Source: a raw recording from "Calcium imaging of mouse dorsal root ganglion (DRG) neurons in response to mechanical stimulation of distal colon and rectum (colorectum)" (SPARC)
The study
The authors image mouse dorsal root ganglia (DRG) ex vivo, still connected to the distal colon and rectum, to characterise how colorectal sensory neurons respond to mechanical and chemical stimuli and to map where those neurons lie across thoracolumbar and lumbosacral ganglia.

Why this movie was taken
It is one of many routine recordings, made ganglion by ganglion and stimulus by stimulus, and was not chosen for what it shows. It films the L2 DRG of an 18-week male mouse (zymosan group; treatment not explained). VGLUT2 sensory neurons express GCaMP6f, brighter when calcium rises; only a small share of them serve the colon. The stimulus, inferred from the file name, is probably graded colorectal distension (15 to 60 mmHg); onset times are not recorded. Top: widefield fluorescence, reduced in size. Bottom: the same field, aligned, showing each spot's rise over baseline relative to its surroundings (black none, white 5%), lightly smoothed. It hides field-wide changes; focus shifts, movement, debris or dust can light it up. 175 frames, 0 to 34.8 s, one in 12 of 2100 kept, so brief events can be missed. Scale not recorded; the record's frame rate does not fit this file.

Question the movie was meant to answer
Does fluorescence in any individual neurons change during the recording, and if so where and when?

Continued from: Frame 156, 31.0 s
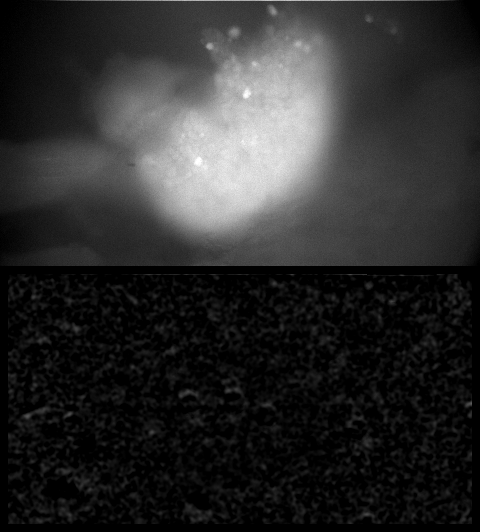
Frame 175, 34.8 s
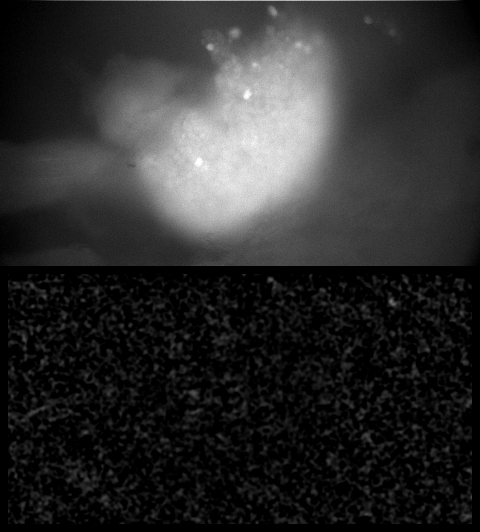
A neuron within the L2 ganglion probably fires while the tissue is almost at rest. A rounded, soma-sized spot below the lower bright cell rises from 31.4 s to about 1.4% above its surroundings near 32.2 s, dips at 33.0 s, rises briefly again and is gone by about 34 s, as two closely spaced bursts would appear through GCaMP6f. It has no dark partner, and it was absent near 14.4 s when the tissue lay in almost the same position, so fixed dust is excluded. Cell detail stays equally sharp, so focus change is unlikely. The signal is small because the cell probably lies deep, under the glow of its neighbours.

The spot at the margin fades into the noise by 31.8 s. Both places also brightened in three other recordings of this ganglion, at varied times and under shear as well as distension. They are therefore probably real neurons with ongoing activity. This burst begins over a second after the release, so it cannot be credited to distension.

The two bright cells do not clearly brighten. The outlying pair keeps swaying, by almost a cell width near 32.8 s, which explains its flickering signal, and the strand's streak comes and goes as a shifting edge would.

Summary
The L2 ganglion holds sensory neurons whose peripheral axons serve skin, muscle and, for a small share, the colon. Colonic stretch should make mechanosensitive endings fire; spikes reaching a soma admit calcium and brighten GCaMP6f. The ganglion was pulled toward its upper margin four times, at about 6.6–11.0, 12.6–17.2, 18.8–23.8 and 25.2–30.2 s, each time farther: roughly a third, a half, one and a half, and over two cell widths. The later pulls began with a jerk, crept and ended in a sudden release. Four growing displacements of 4 to 5 s match the graded 5 s pressure steps (15 to 60 mmHg) used in this kind of preparation (PMC6513768). Another distension recording of this ganglion shows the same sequence, and two shear recordings do not, so distension most likely occurred, though no pressure is recorded. A loosely held outlying pair swayed throughout and swung widely around the jerks. Two small spots, each fixed on the tissue, rose and fell as firing neurons would. The two brightest neurons never clearly brightened further, although the lower one is partly at the recording's brightness ceiling, which could hide a rise.

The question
Yes, probably in two neurons, both weakly. One lies below the lower bright cell: it rose from 31.4 s, peaked near 1.4% at about 32.2 s and was gone by 34 s, with a still fainter elevation before 3.4 s. The other lies where the margin meets the strand: it was clear by 28.2 s, peaked near 2.4% at 28.4 s, and lingered near 1% until 31.4 s. A drifting shadow hides its onset, so it is the less secure. Both places also brightened in three other recordings of this ganglion, at times that do not follow a common stimulus, so ongoing activity is likelier than a distension response. No neuron responded at every step. The other signals track movement: swaying tissue by the strand and at the outlying pair, and fixed dust behind the central crescents and patches. Sampling, movement and blurred, deep cells could hide further responses.

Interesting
1. The ganglion's displacement appears to record the stimulus itself, with steps starting about 6 s apart. Its 0.2 s jumps suit valve-driven filling better than smooth muscle. Confidence: high in the movement, moderate in the cause. Test: record pressure and colon video together, and repeat with the colon uncoupled from the nerve.

2. The margin neuron was active during the largest displacement. It may be a high-threshold colonic afferent, but in other recordings it also brightened between or after movements. Confidence: moderate that it fires, low in its identity. Test: many repeated steps, retrograde tracing from the colon, and recording with the nerve cut to expose spontaneous firing.

3. The outlying pair swayed even when the ganglion was still. They may be neurons in loose sheath tissue, or cells freed by dissection, stirred by the bath. Confidence: high in the loose attachment, low in identity. Test: stop perfusion, and stain for neuronal and satellite glial markers.

